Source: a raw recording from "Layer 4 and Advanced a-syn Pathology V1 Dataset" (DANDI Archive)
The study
Alpha-synuclein preformed fibrils, which seed Lewy-like aggregates, were injected into mouse primary visual cortex (V1). Neuronal calcium was then imaged in vivo, in layer 4 at 3-6 months after injection and, in another mouse line, at a more advanced stage.

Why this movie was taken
It is one of many recordings made to follow activity over time; nobody chose it for what it shows. It is a spontaneous activity run in live Scnn1a-Cre:GCaMP8s mouse 1159, 4 months after injection; the file does not say whether this mouse got fibrils or was a control. GCaMP8s, targeted mainly to layer 4 excitatory neurons, brightens when they fire and does not label aggregates. Left: two-photon fluorescence, fixed contrast. Right: same field, rise above each pixel's 30th percentile in this clip (dF/F), black 0% to white +53%; fine speckle is noise, embossed edges are tissue motion. The clip is an excerpt (raw frames 744-1343 of 3000, recorded at 10 Hz), four averaged per frame, so 0.4 s apart, 0-59.6 s. Frames were rigidly aligned (largest shift 1 px) and smoothed. Brief events are blunted; bleaching is not corrected. Scale not recorded; the picture may be rotated or mirrored.

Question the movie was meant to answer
What spontaneous calcium activity, if any, do the labelled V1 neurons show during this minute, and where and when in the field?

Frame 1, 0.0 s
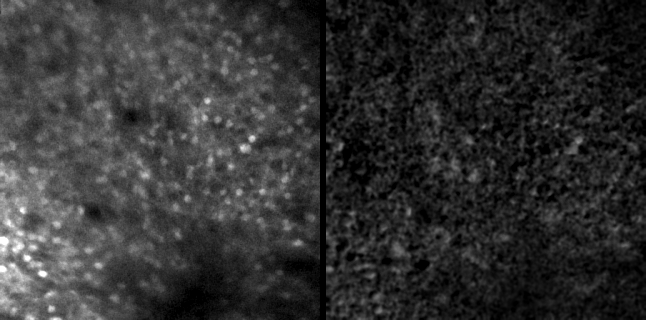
The labelled cells are mainly layer 4 excitatory neurons of mouse V1, the layer that receives visual input from the thalamus and passes it to layers 2/3. When one fires, calcium enters through voltage-gated channels, binds GCaMP8s and brightens the soma, then is pumped out. Layer 4 is known to stay active without a stimulus, driven by thalamic input, recurrent excitation and brain state. This run asks how much of that activity appears here 4 months after injection; aggregates are invisible, and this mouse's treatment is unknown.

Many small, round somata sit in a diffuse glow, probably from their neurites and out-of-focus cells. The brightest crowd into one corner, which could mean stronger expression, higher resting calcium or better optical access, so brightness alone is not evidence of firing. The round dark gaps and broad shaded zone are probably blood vessels or their shadows.

At this moment the population is mostly near baseline. Two touching somata in the sparser cell field look slightly raised, by about a tenth above their surroundings, but slight tissue displacement could produce that in such bright resting cells, so their firing is not established. A few fainter patches barely exceed the noise, and the bright corner shows no matching surge. One frame cannot tell whether any of these calcium levels is rising or decaying.

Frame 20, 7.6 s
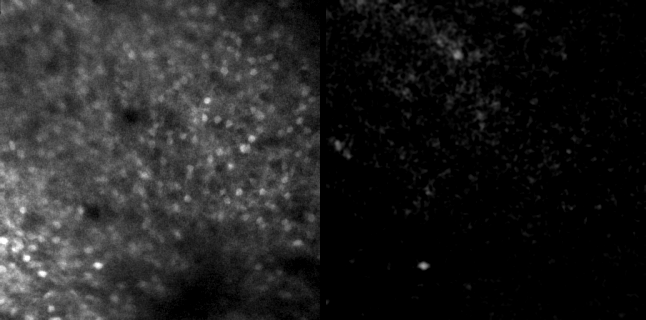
Individual layer 4 neurons are now firing in sparse, staggered episodes rather than as one population burst. A soma near the far edge of the field rises first, peaks around 2.0 s and fades by about 5 s. A mid-field soma reaches the dF/F ceiling by 3.2 s, and another at the margin of the bright corner cluster rises from 4.0 s. Both are strongest near 4.8-5.2 s, when a soma at the field's edge above the cluster also flares briefly. The mid-field cell is back near baseline at 7.6 s, while the marginal one is still raised, also visibly in raw fluorescence. Because GCaMP8s is known to lose half its signal within about a quarter of a second in most layer 2/3 V1 neurons (PMC10060165), such lasting signals probably reflect repeated spikes or bursts. Overlap between cells does not establish coupling.

A faint soma with surrounding haze is now rising farther off. Elsewhere the diffuse signal has sunk, after swinging up and down several times; bleaching cannot do that, so falling neuropil activity or slight focus movement is more likely. The touching pair stays bright in raw fluorescence without a lasting dF/F rise, so that brightness is mostly resting signal.

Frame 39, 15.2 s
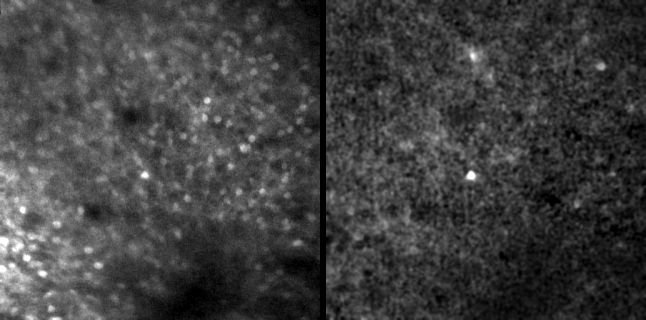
Layer 4 firing stays sparse and passes among scattered neurons, with a loose group of up to about seven raised together near 11.6-12.4 s. The soma at the margin of the bright cluster remains active through 8.8 s, briefly joined by a neighbour, and fades by about 12 s, while the neighbour flickers back near 12.4 s. The hazy soma flagged earlier stays raised through about 12.8 s, strongest near 10 and 12 s. A neuron near the far edge rises at 10.0 s, peaks at 11.6 s and lingers to about 13 s, which suggests continued spiking. A mid-field soma brightens around 8.8 s and again near 12.8 s, suggesting two bouts, although slight tissue motion then makes the second less secure.

The strongest event of this stretch comes at 15.2 s: the mid-field neuron that fired at 3.2-6.0 s goes from barely raised at 14.4 s to near the dF/F ceiling, and its soma stands out in raw fluorescence too. So fast and large a rise probably reflects another spike burst.

The diffuse signal swings widely, high at 11.2-11.6 s, low at 14.0-14.4 s and high again at 15.2 s; shared neuropil activity or focus movement could cause this.

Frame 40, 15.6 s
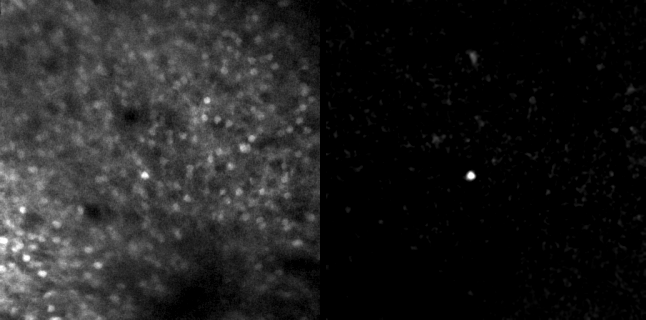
The mid-field neuron that burst at 15.2 s still has high calcium 0.4 s later, while almost everything around it drops below baseline. Its soma remains at the dF/F ceiling and is still bright in raw fluorescence, so the signal belongs to this one cell and not to the shared background. Because GCaMP8s decays quickly, calcium this high probably means the neuron kept spiking, although slow clearance after a large burst is possible.

The wider signal falls by about a sixth within one step, in neuropil and the vessel-shaded zone alike, and deepest around the bright cluster. Resting somata keep their places and relative brightness while mainly the haze between them dims. A focus change should alter the somata more than the haze, so a shared fall in neuropil calcium fits better; in layer 2/3 of V1, neuropil activity is known to vary together over at least 200 micrometres (PMC5519560). This is a drop in shared input or neurite activity, not proof that every neuron fell silent, and the fainter active cells from 15.2 s dim along with it.

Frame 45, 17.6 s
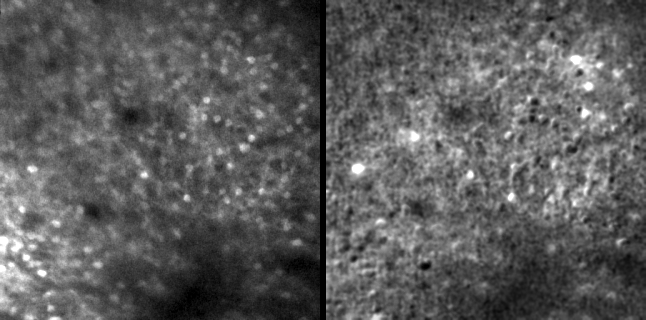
Layer 4 activity now spreads from one bursting neuron to a loose group of others, about ten of some 350 resolvable somata at once. The mid-field cell declines from 15.6 to 17.2 s while the background partly recovers; it takes about 1.2 s to halve, slower than GCaMP8s alone would, so its spiking probably tapers off rather than stopping at once, and it rises again by 17.6 s. Three neurons near the far edge rise in staggered order: one is strong by 16.4 s, then two more join by 16.8 s with a local haze, probably active neurites. Another soma nearer mid-field reaches the ceiling at 16.8 s and again at 17.6 s. Such proximity could reflect shared thalamic or recurrent input, but one episode cannot show coupling.

By 17.6 s, a neuron beside the bright cluster has climbed from faint to the dF/F ceiling, and it also stands out in raw fluorescence, suggesting a burst. Another soma with haze rises on that side.

The diffuse signal then climbs to about a fifth above average, the highest so far. Embossed edges show that the tissue moved slightly at 17.6 s, but the rise in active somata began before that, so part of the surge is probably real shared activity. Dark spots on resting somata fit cells that did not join a rise in the neuropil around them.

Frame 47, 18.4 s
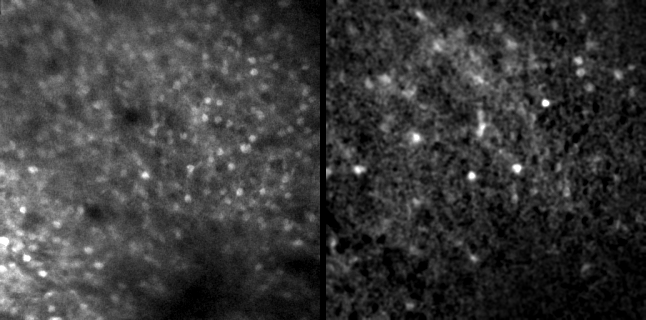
This is the broadest co-active moment so far: about 17 of some 350 resolvable somata are raised at both 18.0 and 18.4 s, while the far-edge group quietens. One mid-field soma goes from no clear signal at 17.6 s to the dF/F ceiling by 18.0 s and stays there at 18.4 s. A second makes a similar jump between 18.0 and 18.4 s, as the background falls around it. Such steep rises in compact somata fit spike bursts, as GCaMP8s is known to respond quickly. The mid-field neuron that burst at 15.2 s has risen again and stays high. Another neuron near the far edge peaks at 18.0 s and halves by 18.4 s, about as fast as the sensor allows.

The soma beside the bright cluster and its hazy neighbour peak at 18.0 s and then fade. Their fall exceeds that of their surroundings, so their calcium is clearing. With only about a twentieth of the cells involved, this is a loose shared episode and not a population-wide burst; common drive or a change in brain state could produce it, and the small tissue movement seen at the same time may mean the animal moved. A short, process-like streak appears mid-field; it could be an active dendrite or a structure shifted into view.

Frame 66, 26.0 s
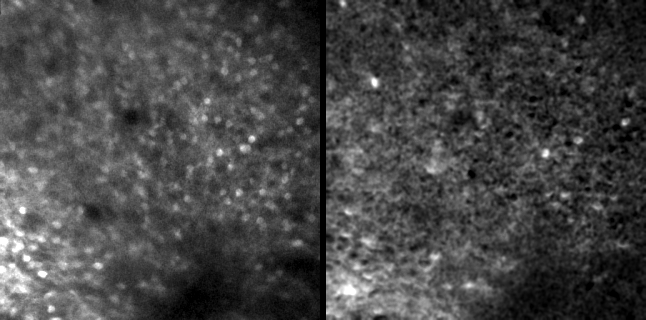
Layer 4 drops from scattered bursting into a lull, broken by one long-lasting neuron, before others become active again. The repeatedly bursting mid-field soma stays strong through 20.4 s, reaching the dF/F ceiling at 19.6 s, with a faint chain of signal, possibly a neurite, leading to a second active soma. Both are fading by 20.8 s, and by 22.4-23.2 s almost no strong cell remains across the field. The exception is a soma cut by the field's edge, which ramps up from about 20 s, sits at the ceiling from 22.8 s and is still raised at 26.0 s. Its raw fluorescence nearly doubles, so it is probably spiking repeatedly. A fainter far-edge soma is raised for much of the same time. The neuron beside the bright cluster weakens but stays modestly raised to 24.8 s, perhaps from continued low-rate spiking.

Activity then returns elsewhere: a soma on the cluster side rises at 24.8 s and strengthens by 26.0 s, when two neurons in the sparser field also brighten in raw fluorescence. The broad rise at 26.0 s is greatest and embossed in the bright cluster, so tissue displacement contributes there, though a few more somata are active too. The earlier mid-field burster now falls below its own baseline, perhaps because its frequent firing has raised that baseline.

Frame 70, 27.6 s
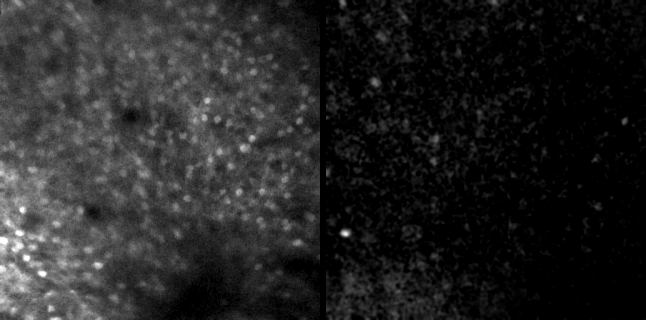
Two neurons fire brief, separate events as the wider signal collapses. A mid-field soma with only weak haze at 26.0 s jumps to the dF/F ceiling by 26.4 s, then shrinks to a faint trace by 27.6 s. Its quick rise and fall fits a short spike burst followed by calcium clearance, though the falling background steepens the decline. Haze beside it lingers to 27.2 s and may come from neurites.

A neuron at the upper margin of the bright cluster is silent at 26.8 s, reaches the ceiling by 27.2 s and stays strong at 27.6 s. Rising against that fall, and bright in raw fluorescence too, it is the most secure event here. The cluster-side soma active at 26.0 s fades gradually, as does the long-active soma at the field's edge.

The diffuse signal peaks at 26.4 s, with more than a dozen somata raised, and sinks below baseline by 27.6 s, most deeply away from the cluster. Slight tissue movement marks the peak, but by 27.6 s the somata are back in their usual pattern, so the low level itself is better explained by less neuropil activity than by refocusing. It still does not show that all those neurons stopped firing.

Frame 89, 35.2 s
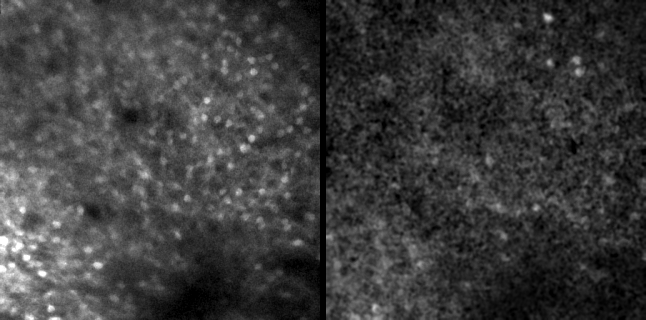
Layer 4 keeps firing in single neurons and small groups, between two field-wide drops in signal. The cluster-margin neuron that was bright at 27.6 s decays through 28.0-28.4 s and is almost gone by 28.8 s, which fits calcium clearance after its spiking stopped. The mid-field soma that burst at 26.4 s is raised again at 30.0 s, beneath a short process-like streak that may be its dendrite, and strengthens by 31.2 s, when two neurons in the sparser field also reach or near the dF/F ceiling. One also stands out in raw fluorescence, so bursts are likely. All three are faint or lost by 32.8 s.

A different sparse-field neuron is active at 34.0-34.4 s and gone by 35.2 s. From 34.4 s a new far-side group joins it: a soma touching the strongest 31.2 s burster, one nearby and an outermost far-edge neuron, the last still strengthening at 35.2 s, when the burster itself returns weakly. This could reflect shared input, but it is one episode.

At the trough at 28.8 s the somata keep their usual pattern and look crisp because the haze around them has dimmed. That argues for less neuropil activity and against a focus change, and it does not show that the whole population stopped firing.

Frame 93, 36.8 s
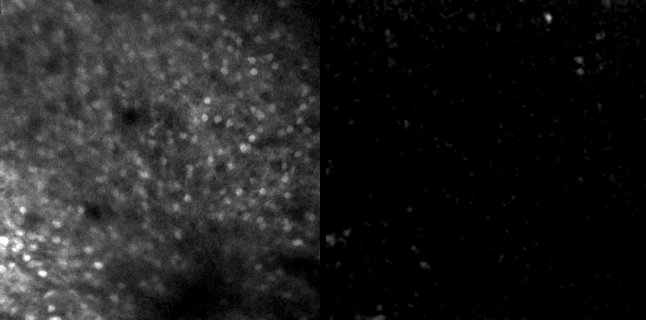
A small far-edge group of layer 4 neurons breaks up cell by cell instead of falling silent together. Its outermost soma stays raised throughout, suggesting continued spiking. The isolated one of the other three fades by 36.0 s. Of the touching pair, one partner loses its signal by 36.0 s while the other persists and strengthens at 36.4 s. Both are weakly visible at 36.8 s, so the first may have fired again. These differing time courses weaken the case for a single shared drive.

A sparse-field soma rises only at 36.0 s, and a soma at the cluster margin brightens modestly from 35.6 to 36.4 s, probably brief spiking.

The embossed surge at 36.4 s includes slight tissue movement. It gives way to the steepest single-step fall so far, about a sixth of the whole signal, although 28.8 s was a deeper trough. At 36.8 s the somata are back in their usual pattern and only their surrounding haze is dim, so this low fits reduced neuropil activity better than refocusing. A process-like streak appears only during the surge, so it may be a displaced structure and not dendritic calcium.

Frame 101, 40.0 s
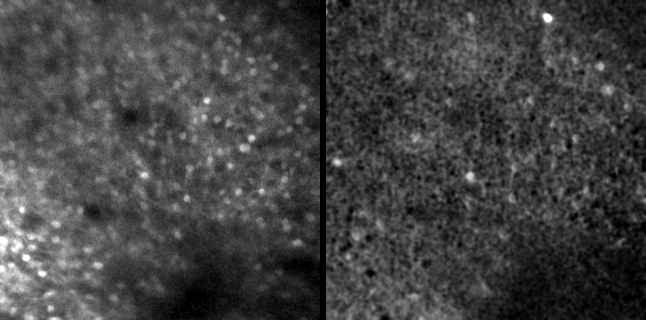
One far-edge neuron now dominates layer 4 activity. Its soma, raised since about 34.4 s, weakens but survives the 37.2 s trough, then sits at the dF/F ceiling from 38.0 to 40.0 s and becomes distinct in raw fluorescence. Because GCaMP8s normally decays within about a second, this neuron is probably spiking repeatedly, although clipping hides individual bursts. The touching pair, by contrast, is almost gone by 37.2 s and does not clearly return.

Other neurons join late. A soma near the edge above the bright cluster is active at 39.6 and 40.0 s. The mid-field neuron that burst at 15.2 s shows faintly at 38.8 s, is lost by 39.6 s, then rises sharply at 40.0 s and brightens in raw fluorescence, probably from another burst. Two far-edge somata also rise then.

The field-wide signal is lowest at 37.2 s, about an eighth below average with the soma pattern unchanged, then rebounds, fades and returns at 40.0 s. Residual signal lies on opposite sides at 38.8 and 39.6 s, so neuropil activity may differ by region; slight tilt is also possible. A process-like streak again accompanies the surge, so dendritic calcium is not secure.

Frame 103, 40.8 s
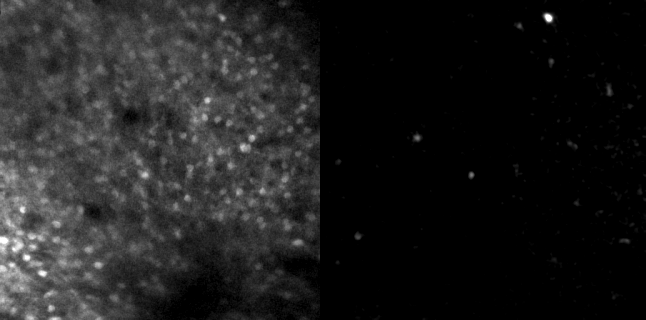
The far-edge neuron keeps its calcium high while the wider signal collapses around it. Its soma stays at the dF/F ceiling through 40.8 s, so continued spiking remains the best explanation, although clipping still hides individual bursts.

The hazy mid-field neuron on the cluster side that fired near 18 s joins again: only a hazy patch at 40.0 s, it becomes a distinct soma with a halo, perhaps neurites, at 40.4 s against the falling background, then dims by 40.8 s. That fits a brief burst followed by clearance. The mid-field soma that rose at 40.0 s strengthens at 40.4 s and then halves. A small soma near the far-edge neuron and one within the bright cluster stand out modestly from 40.4 s; their firing is less certain. The soma above the cluster and the far-edge pair fade, but their decay is exaggerated by the wider drop.

By 40.8 s nearly all the field is below baseline, yet many sparse-field somata remain distinct in raw fluorescence, in their usual pattern, as their haze dims. A focus change should disturb the somata more than the haze, so this fits a shared fall in neuropil activity, not silence of every neuron. The process-like streak breaks up with the drop.

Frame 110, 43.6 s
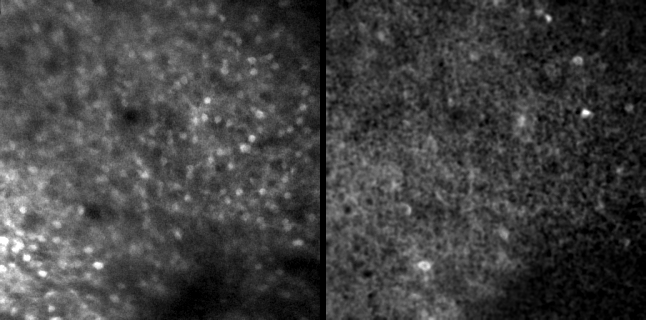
The long-active far-edge neuron is finally weakening, and other layer 4 neurons take over. Its soma stays at the dF/F ceiling through 42.8 s and is clearly weaker by 43.2-43.6 s even as the background surges, so its calcium is really clearing as spiking slows.

The mid-field soma fades by 42.4 s, then is raised again at 42.8 s and still visible at 43.2 s against a falling background, probably a second short bout. At 43.6 s a sparse-field neuron that also burst at 16.4 and 31.2 s, silent 0.4 s earlier, reaches the ceiling and stands out in raw fluorescence, as a spike burst would. The soma at the cluster margin that fired at 4-9 s also brightens, its ring shape fitting GCaMP8s in cytoplasm around a dimmer nucleus, though saturation or slight displacement could mimic that. Another far-edge soma and a hazy mid-field patch, perhaps neurites, rise less securely.

The field-wide surge at 43.6 s is strongest toward the cluster. The somata stay in their usual pattern, so it is probably a rise in shared neuropil activity; resting somata that do not join it look dark against it.

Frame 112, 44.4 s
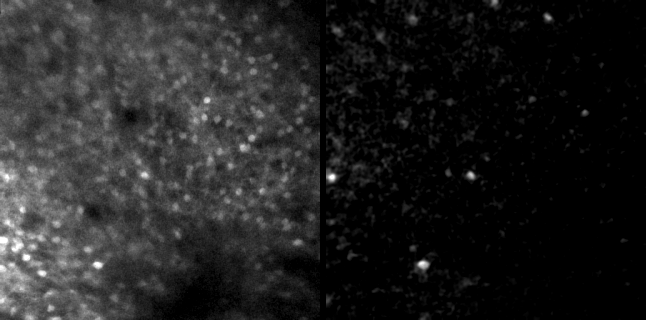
Three neurons, at the cluster margin, above the cluster and in mid-field, now carry the strongest calcium signals as an earlier burst ends. The ring-shaped soma at the cluster margin fills in to the dF/F ceiling by 44.0 s and stays strong at 44.4 s, also bright in raw fluorescence, so it probably kept spiking. The repeatedly active mid-field soma and another at the field's edge above the cluster, neither evident at 43.6 s, jump up together by 44.0 s and persist as the background falls. Both probably burst; their timing permits shared input but does not show it.

The sparse-field neuron fades to a faint trace by 44.4 s; it loses half its own signal in one step, so its calcium is clearing. The long-active far-edge soma remains moderately raised, while its ring-like neighbour disappears.

The field-wide collapse again leaves resting somata distinct and in their usual pattern, so a fall in neuropil activity explains it better than refocusing, although slight tissue shift is present.

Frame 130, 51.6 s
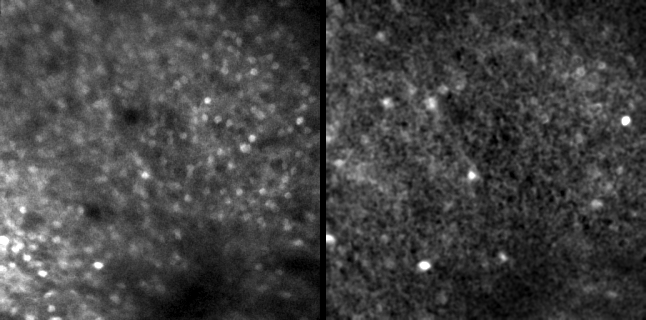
Layer 4 activity is now dominated by two widely separated neurons with long-lasting calcium, while others come and go. The cluster-margin soma weakens by 45.6 s, rises again from 46.0 s, reaches the dF/F ceiling at 47.6 s and stays there through 51.6 s, strongest near 50.0 s on a low background, so a second bout of spiking is likely. A neuron on the far side, nearer the shaded zone, is silent at 45.6 s, strong by 46.8 s and raised through 51.6 s with a dip near 50.0 s; it also stands out in raw fluorescence and had fired at 10-13 s. GCaMP8s decay alone would not sustain these signals, so both probably fire repeatedly. The earlier long-active far-edge neuron flares once more at 45.2-46.0 s and is nearly back to baseline by 50 s, and a sparse-field soma bursts at 46.0 s. One partner of the touching bright pair is raised at 45.6-48.4 s.

The mid-field soma from 44.4 s nearly disappears at 46.8 and 49.2 s and returns at 48.0, 50.8 and 51.6 s. At 50.8 s it reaches the ceiling without any background surge, so that bout is real.

At 51.6 s the diffuse signal surges and two hazier somata brighten. A thin process reaches from the mid-field soma toward one of them. This could be an active dendrite, and it does not show a connection.

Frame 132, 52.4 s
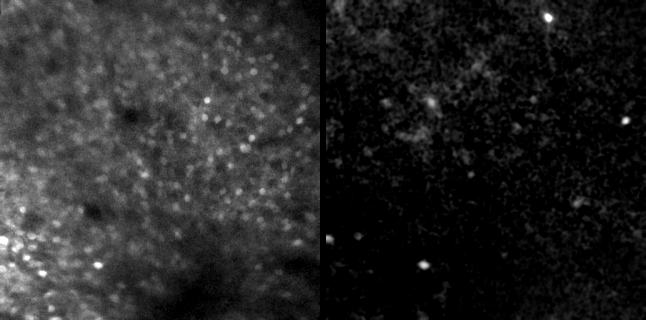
The far-edge neuron that dominated the field from 38.0 to 42.8 s fires again as several others wind down. Its soma is only a faint speck at 52.0 s and is well past the dF/F ceiling by 52.4 s, brightening in raw fluorescence too. Rising against a collapsing background, this is probably a fresh spike burst; the faint streak trailing from it may be a neurite.

The mid-field soma weakens by 52.0 s, before that collapse, so its calcium is probably clearing. Its attached process turns patchier but outlasts much of the soma's decline, then breaks up, leaving its identity uncertain. One hazy soma sharpens at 52.0 s as its neighbour fades. A sparse-field soma and one in the cluster rise at 52.0 s and dim by 52.4 s, the former nearly to baseline.

The other far-side neuron, strong since 46.8 s, loses about a third of its signal between 52.0 and 52.4 s, and the cluster-margin neuron declines as well, so both have probably slowed their spiking. The wider drop is deepest around the cluster and shaded zone, while resting somata stay visible in their usual pattern, which fits a shared fall in neuropil activity better than refocusing.

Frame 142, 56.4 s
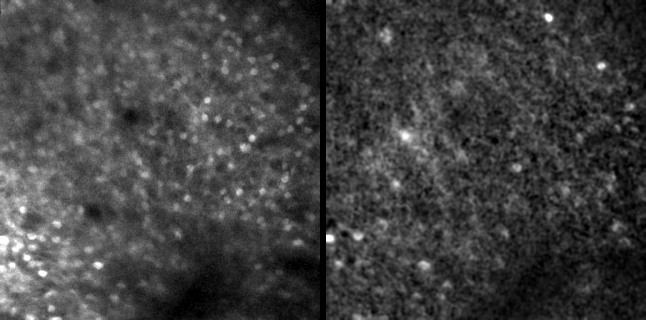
Layer 4 firing thins to one persistent neuron, then broadens late in the interval. The far-edge neuron that burst again at 52.4 s stays at the dF/F ceiling throughout, probably through repeated spiking. The other far-side neuron, active since 46.4 s, is nearly back to baseline by 53.2 s even though the background has partly recovered; its calcium halves about every 0.5 s, slower than GCaMP8s itself, so its spiking probably tapers off. The cluster-margin soma keeps weakening and is faint by 54.8 s, ending its long bout. Two adjoining somata near the cluster are raised only at 54.4-55.2 s.

By 56.4 s a different far-side neuron has neared the ceiling and stands out in raw fluorescence, a likely burst. A mid-field soma with radiating haze, perhaps neurites, also rises, but is indistinct in raw fluorescence. A bright soma where the cluster meets the field's edge strengthens from 55.2 s, though dark fringes and its very bright resting signal make this less secure.

The field-wide swings leave different sides darker at 53.6 and 55.2 s, so neuropil activity may vary by region, with slight tilt also possible. The 56.4 s surge comes with about nine raised somata, so part of it is probably shared activity.

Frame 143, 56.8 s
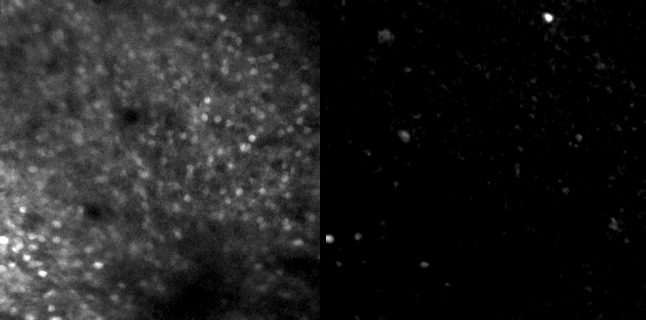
One neuron at the far edge keeps its calcium high while the wider signal collapses, and most other active layer 4 neurons lose theirs. Its soma has been at the dF/F ceiling since 52.4 s and stays distinct in raw fluorescence, so continued spiking is likely. The other strong far-side soma falls to a faint trace and also dims in raw fluorescence; it drops far more than its surroundings, so its calcium is really clearing after a short burst.

The hazy mid-field soma survives as a weaker oval, while its radiating haze disappears, so that haze is not secure evidence of active neurites. A nearby soma nearly vanishes. Two cluster somata stay raised, one strongly, against the falling background, which supports some real calcium there, although the signal floor now hides any motion fringes.

The field loses nearly a fifth of its signal in 0.4 s, the steepest fall so far. Residual speckle persists mainly on the far side, and resting somata stay distinct in their usual pattern. That fits a shared fall in neuropil activity better than tilt or refocusing, and it coincides with many fewer raised somata, but it does not show that the whole population fell silent.

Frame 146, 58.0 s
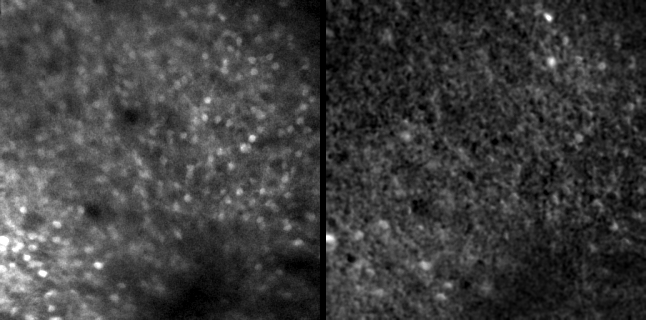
One far-edge layer 4 neuron stays active as another fires near it. The first keeps its soma at or near the dF/F ceiling through 57.6 s, then looks smaller at 58.0 s despite a rising background, so its calcium may be starting to clear. The second, in the sparse field close by and last clearly active at 34.4-35.2 s, has no clear signal at 57.6 s and is near the ceiling by 58.0 s. Its compact, steep rise suggests a spike burst, but with only one time point and a rising background its course is unknown.

The mid-field oval soma fades as the background recovers, so its calcium is really clearing. The cluster-margin neuron strengthens by 57.2 s and then loses contrast, probably after a short bout. The bright cluster soma at the field's edge dips at 57.2 s and returns, which small movement could mimic.

The diffuse signal recovers over about a second, first patchily toward the cluster and the opposite side, then everywhere. Some resting somata look dark at 58.0 s because they do not share the rise around them; with the soma pattern otherwise unchanged, this fits returning neuropil activity better than refocusing.

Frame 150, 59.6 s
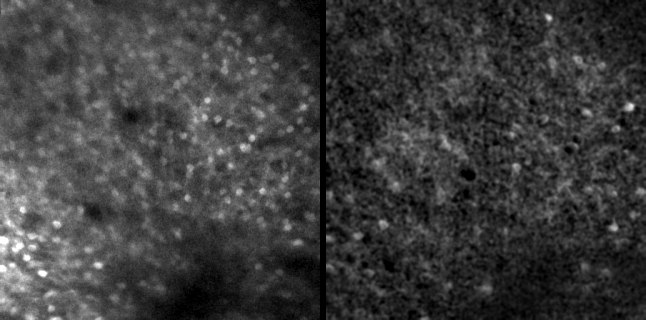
As the minute ends, layer 4 activity is still moving between scattered neurons. The long-active far-edge soma and the second neuron beside it both stay strong at 58.4 s, then weaken with the falling background. By 59.6 s the background has recovered but the second neuron is nearly lost and the first is only modestly raised, at about half its level of two seconds earlier, so calcium has really fallen in both. The cluster-margin soma and the bright cluster soma at the field's edge also fade and do not return, which fits spiking having stopped.

Two sparse-field somata stand out at 58.8 s against the drop, then vanish into the 59.2 s trough, so brief spiking is only tentative. At 59.6 s a different far-side neuron comes close to the ceiling and a neighbour rises modestly; the first probably burst. The field-wide rebound leaves some non-participating somata dark against brighter neuropil, and the mid-field burster again sits below its own baseline.

Overall, the minute shows sparse, staggered single-cell and small-group activity. More somata are raised when the diffuse signal is high, so the swings are probably partly shared activity, but there is no population-wide burst and no basis for attributing the pattern to alpha-synuclein pathology.

